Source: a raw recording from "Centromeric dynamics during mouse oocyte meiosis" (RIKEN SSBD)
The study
A collection of confocal time-lapses of mouse oocytes on SUMO, PIAS ligases, Sgo2 and PP2A at centromeres, and on centromeric cohesion.

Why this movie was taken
It is one of several recordings of oocytes expressing mNeonGreen-PIAS(dn)-Rec8f(nc)-CENP-C, dominant-negative PIAS tethered to kinetochores through what is, by its name, a non-cleavable Rec8 fragment. Sister recordings use the version named as cleavable. Left panel: fluorescence, a maximum projection of 10 planes 2.6 µm apart; green is mNeonGreen on the fusion, magenta is H2B-mCherry (chromosomes). Right panel: transmitted light, middle plane only. 0.119 µm per pixel, field 30 µm; 145 frames about 5.58 min apart, 0 to 803.2 min. The stage at the first frame and any treatment times are not recorded. Fourteen frames are missing and black. Whole-field jumps are probably the microscope re-centring. Images are smoothed, gamma 0.8, with fixed contrast per channel, so a weak channel can show mostly background; bleaching is uncorrected. The projection hides depth, and chromosomes can lie outside the field.
Question the movie was meant to answer (inferred from the caption): with this tethered fusion present, where is the green signal over time, and how do the chromosomes behave?

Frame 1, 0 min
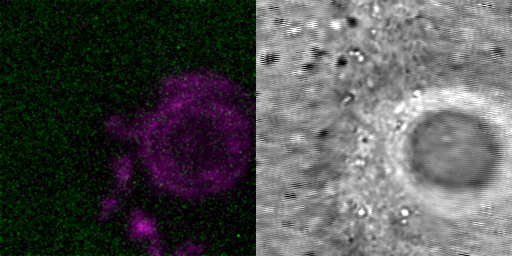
The cell is a fully grown mouse oocyte, apparently still in or just leaving prophase I. A large round nucleolus shows in transmitted light, and H2B-mCherry chromatin wraps it in a ring, with looser clumps trailing to one side. No separate condensed bivalents or spindle arrangement can be recognised. The chromatin ring resembles the surrounded-nucleolus state that, in other work, marks meiotically competent oocytes. The nuclear envelope is not clearly outlined, so I cannot place the cell exactly relative to its breakdown.

Normally, meiotic resumption condenses the chromosomes into bivalents, held together by Rec8 cohesin and crossovers. At anaphase I, separase cleaves Rec8 along the arms and homologues part, while Sgo2 and PP2A protect centromeric Rec8, keeping sister chromatids paired until meiosis II. SUMO, attached with help from PIAS ligases, is the suspected regulator here. CENP-C should dock the dominant-negative PIAS at kinetochores, disturbing that pathway locally. The non-cleavable Rec8 fragment should keep separase from releasing it at anaphase I, unlike the cleavable version.

The mNeonGreen channel shows no convincing centromeric foci. Its diffuse speckle is only about half as bright over the chromatin and nucleolus as over the cytoplasm. The fusion may therefore already be present but kept out of the nucleus, away from the centromeres, although cytoplasmic autofluorescence could look the same.

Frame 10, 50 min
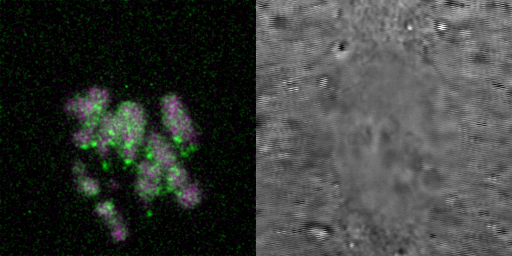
The oocyte has resumed meiosis. At 11 min the nucleolus still sits in a smooth, granule-free nucleus, which places the cell in prophase I at the start. By 17 min the nucleolus is shrinking, at 22 min only a small remnant is left, and by 45 min it is gone. Over the same period, the chromatin ring collapses and resolves into compact, partly clustered bodies, probably bivalents. This fits nuclear envelope breakdown at about 17 to 22 min, presumably driven by Cdk1, though the envelope's loss is not directly resolved.

The mNeonGreen fusion reaches the centromeres first. It is dimmer over the chromatin than in the cytoplasm until 17 min, shows faint foci at 22 min and bright ones by 28 min, many later seen at chromosome ends, where mouse kinetochores lie. CENP-C docking would explain such rapid capture. A coat along the arms builds more slowly, roughly doubling between 28 and 45 min and slipping slightly by 50 min, so targeting is not purely centromeric; PIAS DNA binding or surplus fusion could explain this. As the cytoplasmic signal falls to about a third meanwhile, a cytoplasmic pool probably gained access to chromosomes at breakdown, although new synthesis could contribute.

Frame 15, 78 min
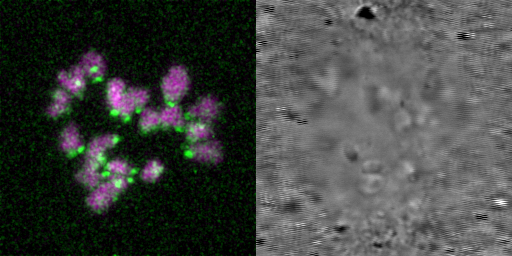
The oocyte is in early prometaphase I, and its chromosomes are individualising and moving outward. The crowded cluster loosens from 56 to 67 min. By 73 to 78 min, compact bodies, probably bivalents, surround an almost chromatin-free centre, many with centromeric foci facing inward and arms outward. In other work on mouse oocytes, growing microtubules push chromosomes to the surface of an acentrosomal microtubule ball, before they form a belt around the early spindle. That probably explains this arrangement, although microtubules are unlabelled and the projection hides depth. It suggests the fusion does not block this early step.

The mNeonGreen fusion is becoming more selectively centromeric: its arm coat has lost about a quarter of its peak signal while foci at chromosome ends stay bright and sharpen. Bleaching alone should dim both, so weakly bound arm fusion is probably released or redistributed to CENP-C sites at kinetochores. Most of the arm coat is still there, so the arms are only beginning to lose it. Homologue separation is not evident.

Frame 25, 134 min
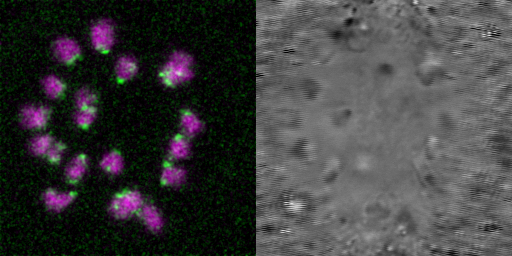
The oocyte is advancing through prometaphase I, and its chromosomes are spreading from a crowded group into an open ring of compact bodies, probably bivalents, around a widening chromatin-free centre. The ring is clear by 106 to 117 min and largely kept at 134 min. Because a multi-plane projection would show chromosomes lying over or under that centre, this is probably a prometaphase belt seen roughly along the spindle axis. In other mouse oocytes, chromosomes form such a belt around the growing acentrosomal spindle. The granule-poor middle in transmitted light is compatible with a spindle, but microtubules are unlabelled.

Most centromeres still face inward with arms outward, as kinetochore–microtubule contacts would favour. At 134 min, a few bodies carry foci at both ends, perhaps bivalents reorienting, but stable biorientation cannot be inferred.

The mNeonGreen fusion remains mainly centromeric. The foci now also look weaker, by 117 to 134 min, so bleaching or focal depth may contribute alongside real loss. Homologues show no separation.

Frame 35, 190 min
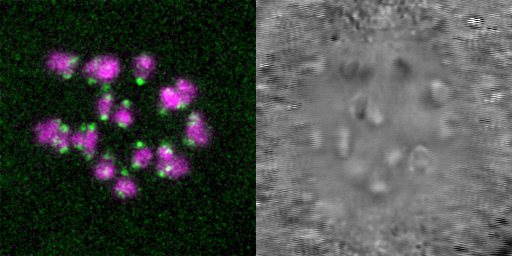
The oocyte remains in prometaphase I, and its bivalents are drawing inward and trying out bipolar orientation without yet forming a stable plate. The open ring persists to 145 min, then flattens from about 25 to 17 µm across one axis by 178 min while its width changes little. One-axis flattening suggests the belt is tilting relative to the projection, perhaps as the spindle turns or elongates, though true congression may contribute.

At 178 min, several neighbouring bivalents line up in a row, some with centromeric foci at opposite ends, as expected if homologous kinetochores are pulled toward opposite poles. By 190 min the row has dispersed and some bodies occupy the former clear centre, so this alignment was transient. Some foci jut beyond the H2B-mCherry chromatin, probably centromeres under microtubule tension.

The mNeonGreen fusion stays mainly centromeric, without the continued dimming suggested at 134 min. No homologue separation is evident.

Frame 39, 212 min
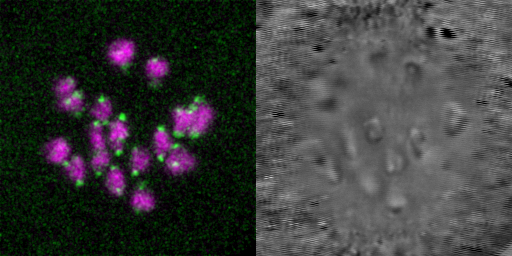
The oocyte is still in prometaphase I, but more bivalents now seem to be orienting along one shared axis, probably that of a bipolar spindle. Between 195 and 212 min, several inner bodies become or remain elongated in parallel, with mNeonGreen foci at opposite ends and continuous H2B-mCherry chromatin between. This is the shape expected when homologous kinetochores are pulled toward opposite poles while arm cohesion and crossovers resist. Their parallel alignment suggests the spindle axis lies largely in the image plane, although microtubules are unlabelled.

Orientation is ahead of congression. The inner bivalents gather into the former clear centre, while two bodies lag at one end, their visible foci mostly facing the group; they may lack stable biorientation. The group's extent along the shared axis grows from about 17 to 20 µm, so the earlier flattening was not steady progress toward a plate.

The fusion stays mainly centromeric and has not prevented apparent bipolar tension. Homologues have not separated.

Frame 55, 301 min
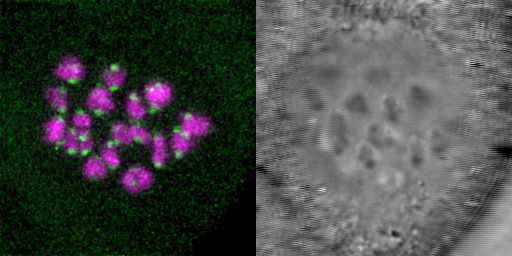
The oocyte is still in prometaphase I. Its bivalents congress toward a plate but do not hold it. The group's extent along the probable spindle axis falls from about 20 µm at 212 min to about 16 µm by 223 to 245 min, widens to about 18 µm at 257 min, then narrows to about 12 to 13 µm from 273 to 290 min, drawing the earlier laggards to its edge, while its width stays near 20 µm. By 301 min it has loosened again to about 16 µm. Congression is therefore repeated and partial, not one steady approach. Unequal or changing kinetochore pulls could cause this, but spindle rocking in the projection could contribute.

Several bivalents keep mNeonGreen foci at opposite ends along that axis, with H2B-mCherry chromatin between them, so apparent bipolar tension persists without lasting alignment. Whether the fusion delays alignment cannot be judged from this oocyte alone, as mouse prometaphase I normally lasts hours.

The fusion remains mainly centromeric. The cytoplasm is also brighter than the space outside the cell, consistent with an unbound pool or autofluorescence. Homologues have not separated.

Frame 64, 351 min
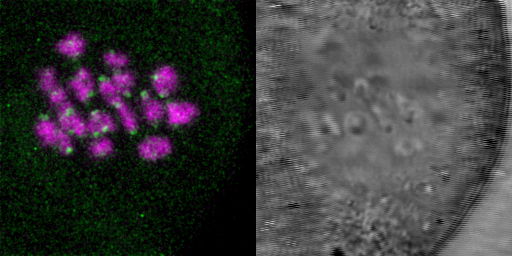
The oocyte remains in prometaphase I, about 5.5 h after breakdown, with its bivalents still under apparent bipolar pull but not collected into a plate. The group stays about 15 to 16 µm deep along the probable spindle axis and 19 to 20 µm wide, so there is no net congression. Individual bivalents keep shifting, and bodies remain scattered at the periphery.

At 318 to 324 min several inner bivalents lie elongated nearly in parallel, some with centromeric foci at opposite ends. By 346 to 351 min several tilt away from that direction, and one is drawn out into a thin, oblique rod. Kinetochore pulls on stretched bivalents, with a turning spindle, probably explain this, but projection overlap could make a body look longer.

The granule-poor zone around the chromosomes persists, without clear movement toward the cortex. The mNeonGreen fusion stays centromeric, though its foci look weaker by 351 min; bleaching or depth could explain this as readily as release. Homologues have not visibly separated.

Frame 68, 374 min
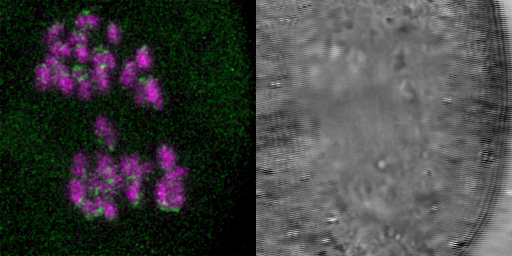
The oocyte has entered anaphase I, about 5.9 h after breakdown. At 357 to 368 min the bivalents gather only loosely, still about 13 µm deep, and several are stretched along the spindle axis with centromeric foci at opposite ends. By 374 min two groups of smaller bodies lie roughly 15 µm apart between centres, so homologues parted within one frame interval. APC/C-activated separase has presumably cleaved arm Rec8, letting kinetochore pulls and spindle elongation carry homologues apart. Anaphase thus began without a tight plate. One body remains between the groups, its visible focus toward the nearer one; it is probably a laggard, and its attachment is unknown.

The mNeonGreen fusion persists on both groups, partly along the poleward rim of one. This is expected if separase cannot cut its Rec8 fragment, but an oocyte with the cleavable version also keeps foci on both groups soon after anaphase, so persistence this early does not prove it. The foci were bright again at 368 min, so the weakness at 351 min was not lasting release. The tethered fusion has not prevented bulk homologue separation; whether sister chromatids remain paired cannot be resolved yet.

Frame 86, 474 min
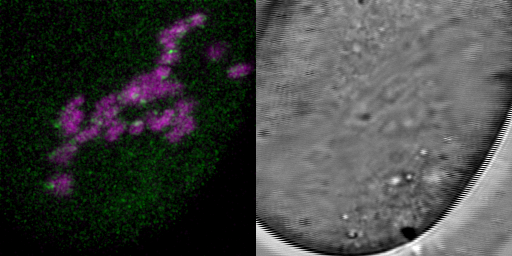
The oocyte divides through its middle after anaphase I, and the chromosomes of one daughter then spread out again. At 379 min the two chromosome groups are already at least 20 µm apart, and the cortex folds inward midway between them; by 385 to 390 min this furrow cuts deep across the cell, with a membrane bleb at its mouth. The midzone probably positions the furrow, since it forms midway between the groups. The body that lagged at 374 min is probably the dim one now trailing the nearer group. No chromosomes are in view from 396 to 441 min, while a cleft remains between two large, rounded bodies, both with cytoplasmic signal. In other mouse oocytes, a spindle that completes anaphase near the centre cleaves the cell almost symmetrically (PMC6168559). That fits the lack of clear cortical spindle movement here.

The cell followed from 446 min is probably the daughter that took the laggard, and it nearly fills or exceeds the 30 µm field, too large for a typical polar body. Its chromosomes spread from a clump about 12 µm long at 457 min to a string of about 28 µm by 474 min, with outlying bodies. Microtubules reassembling for meiosis II probably pull them apart, without a plate. The fusion remains at centromeric foci, though fewer are distinct; whether sister chromatids have separated cannot be resolved.

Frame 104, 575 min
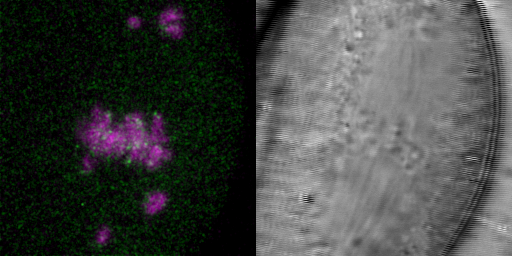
The cell is assembling a bipolar meiosis II spindle and repeatedly drawing most of its chromosomes to the middle, but congression is incomplete. By 480 to 485 min the string has broken into a central cluster and bodies strewn over about 30 µm on both sides, some probably near the spindle poles. A first, small plate forms by 491 to 502 min, about 7 to 9 µm by 5 to 6 µm, yet several bodies stay off it. It does not last: the cluster opens to about 14 by 10 µm at 530 min, as bodies join and protrude from it, then draws in again to a crude plate about 11 µm wide and 6 to 8 µm deep at 569 to 575 min. Parallel striations in the granule-poor cytoplasm on both sides are probably microtubule bundles.

At least four bodies remain off the plate at 575 min, on both sides and spread over about 25 µm along this axis. They probably lack stable biorientation. The smallest could be single chromatids, which have no sister kinetochore to face the opposite pole, but end-on views or small chromosomes are equally possible.

The mNeonGreen fusion persists as weak centromeric foci, without clear sister pairs, so centromeric cohesion remains untested. The elongated cell extends beyond the field, as expected for one of two large daughters.

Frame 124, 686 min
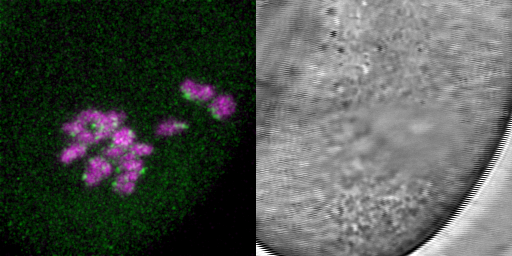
The cell stays in meiosis II with an unstable chromosome plate, while its spindle turns. The cluster tightens into a plate about 11 µm long and 5 to 6 µm deep at 591 min, throws out protruding bodies at 630 min, tightens again by 647 min, then opens to about 10 by 10 µm by 686 min. Unsteady kinetochore attachments could explain this. Spindle tilt may also broaden the last view, since the striations fade and the plate-to-outlier axis swings by roughly 40°.

A polar group of two or three bodies stays about 14 µm from the plate, with several centromeres facing it, so these chromosomes remain uncongressed. The laggards on the opposite side are no longer distinct; they may have joined the cluster. At 686 min, a body between plate and polar group has its mNeonGreen focus drawn out toward that group, probably a centromere under poleward pull.

The fusion persists at centromeres. There is no synchronous anaphase II, but whether the scattered bodies are single chromatids or paired sisters remains unresolved.

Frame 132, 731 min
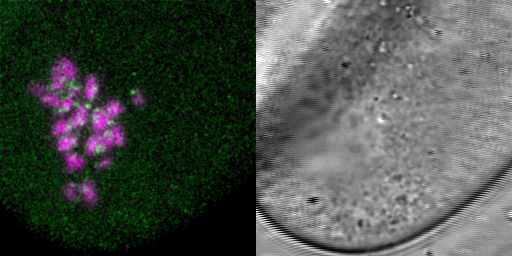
The cell stays in meiosis II, and its spindle is probably still turning while the chromosomes remain unstably aligned. By 708 to 714 min the cluster opens into a loose disc about 13 µm across, with dark bodies visible in the round granule-poor zone, as expected for a plate seen nearly face-on. By 731 min it is about 17 µm long and 9 µm wide, partly in two rows. Centromeric foci lie in or near the gap rather than leading outward, so this is unlikely to be anaphase II.

The former polar group comes closer and dims by 714 min. Late congression or foreshortening by spindle tilt could explain this. Other bodies lie off the main group at 731 min, so alignment remains incomplete.

At 714 min roughly 20 bodies can be distinguished, close to the 20 sister pairs of a normal meiosis II oocyte. Wholesale sister separation therefore looks less likely, although overlap could hide single chromatids. The mNeonGreen fusion persists at centromeres.

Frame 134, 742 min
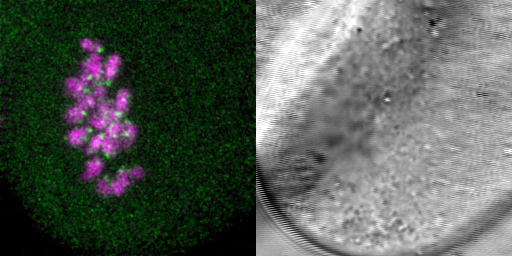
The cell is still in meiosis II. Its chromosomes are shifting along a long, loose band rather than dividing, probably because kinetochore attachments keep changing while the spindle turns. The two partial rows seen at 731 min do not move apart. By 742 min, chromosomes bridge the gap between them and the group keeps its width of about 8 to 9 µm, which strengthens the case against anaphase II.

The band lengthens from about 17 to 20 µm by 736 min, as several bodies at one end move about 2 µm away from the rest. It then shortens slightly to about 19 µm as they draw back. The nearby single outlier seems to join the band's flank by 736 min. This could be late congression, although a turning spindle could bring it closer only in projection.

The mNeonGreen fusion stays in centromeric foci scattered through the band, without two poleward-facing sets. About 20 bodies remain distinguishable, which again gives no sign of wholesale sister separation, though overlap limits the count.

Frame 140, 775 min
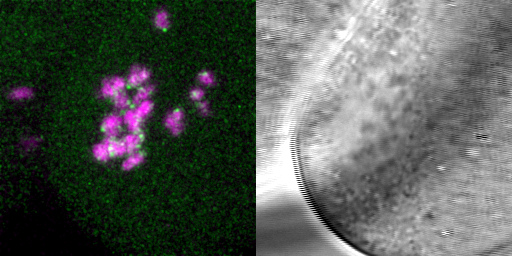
The cell remains in meiosis II, and its band of chromosomes is losing alignment rather than dividing. At 747 min one body lies apart from one end of the band, and by 753 min about four separate from the other. The main cluster shortens from about 19 to 12 µm by 775 min, partly because it has shed these ends. The apparent incorporation of outliers at 742 min was therefore not lasting congression.

The single body drifts from about 10 to 12 µm from the cluster centre, its focus mostly facing the cluster. The other group swings from the cluster's end to its flank. Because the two do not turn together, simple spindle rotation is insufficient; unstable or unbalanced kinetochore attachments are probable, though depth changes could contribute. Two dim bodies near or beyond the opposite cell margin may belong to the adjacent cell.

The mNeonGreen fusion persists at centromeres. With roughly 18 to 20 bodies, excluding those two, and no opposing sets, anaphase II or wholesale sister separation remains unsupported. Some small outliers could still be single chromatids.

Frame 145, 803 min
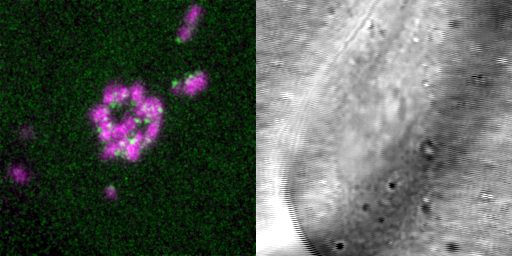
The cell ends the recording still in meiosis II, regathering most of its chromosomes rather than separating them. Elongated bodies lie roughly parallel at 786 min, and by 803 min the main group closes into a ring about 9 µm across, with several centromeric foci on its inner side. This is probably a chromosome belt or plate seen nearly along the spindle axis, so part of the apparent compaction may be spindle turning.

Alignment remains incomplete. The largest body of the side group apparently rejoins the ring, but the others lag, one small body's focus leading toward the ring. Another small body emerges opposite, about 8 to 9 µm from the ring's centre, and could be a single chromatid. The distant outlier becomes a rod with its centromere facing the group, probably under pull.

The mNeonGreen fusion persists at centromeres to the end, so it permits homologue separation, but stable meiosis II alignment never follows. Whether the fusion causes this needs a control. Without anaphase II, its effect on sister separation remains untested.

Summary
Oocyte meiosis depends on cohesion being lost in two steps. Separase, as known from other work, cuts arm Rec8 at anaphase I, while protected centromeric Rec8 keeps sisters paired. This oocyte began in prophase I, with chromatin ringing its nucleolus, and resumed meiosis at about 17 to 22 min. Its chromatin condensed into probable bivalents, which spread into an open belt by 106 to 134 min. From about 195 min, many stretched between opposed centromeres, as if pulled by a bipolar spindle, but congression at 273 to 290 min did not last. Homologues parted between 368 and 374 min from a loose arrangement, leaving one body between the groups. A furrow formed midway between the groups at 379 min and cut deep by 390 min, giving two large cells instead of an oocyte and a small polar body. One was followed into meiosis II: its chromosomes scattered over about 30 µm by 480 min, formed a small plate at 491 to 502 min, lost it, and repeatedly gathered and loosened. At 803 min most form a ring, with several bodies still outside. No anaphase II is seen.

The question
The movie answers partly. The mNeonGreen fusion is dim over the nucleus at 0 min, marks centromeres by 22 to 28 min, builds an arm coat that peaks near 45 min, then becomes mainly centromeric (190 min). It remains on both separating groups (374 min) and in foci to 803 min. This fits a non-cleavable tether but does not prove it: in two oocytes with the cleavable version, weak foci also persist, at roughly 35 to 50% of their late meiosis I level, against half or more in this oocyte and two others with the non-cleavable version. Homologues separate (374 min), so the fusion does not block anaphase I. Meiosis II alignment stays unstable (491 to 803 min). The controls support a link: outside the main chromosome group lies a median of 19% of the H2B-mCherry signal here, and 31% and 15% in the two other non-cleavable oocytes, but about 0 and 5% in the two cleavable ones. Five oocytes are few, depth and expression were not matched, and untethered controls are missing, so cause is not shown. Sister cohesion remains unresolved, and chromosomes leave the field from 396 to 441 min.

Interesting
1. Centromeres capture the fusion first, within about 10 min of breakdown; an arm coat follows and then fades. Rapid CENP-C docking plus weaker PIAS or chromatin binding could explain this order. I am confident of the pattern, not the cause. Photobleaching recovery and fusions lacking the PIAS DNA-binding or CENP-C part would test it.

2. Anaphase I starts without a tight plate and leaves a probable laggard. In other work, rare misaligned bivalents do not stop mouse meiosis I (PMC3898714). A cleavable-version oocyte also entered anaphase from a loose group, so the non-cleavable link is not needed for this; weakening of the checkpoint by either fusion stays possible. Imaging Mad2, securin and microtubules against untethered controls would help.

3. Chromosomes repeatedly leave the meiosis II group, more than in the cleavable controls, and some bodies are small. Persistent dominant-negative PIAS could cause early loss of centromeric cohesion, giving single chromatids that cannot biorient; unstable attachment of intact pairs is the alternative. Instability is clear, but single chromatids are only possible: about 20 bodies argue against wholesale separation, and overlap makes counts unreliable. Chromosome spreads with paired-kinetochore counts, and cold-stable microtubule staining, would distinguish them.

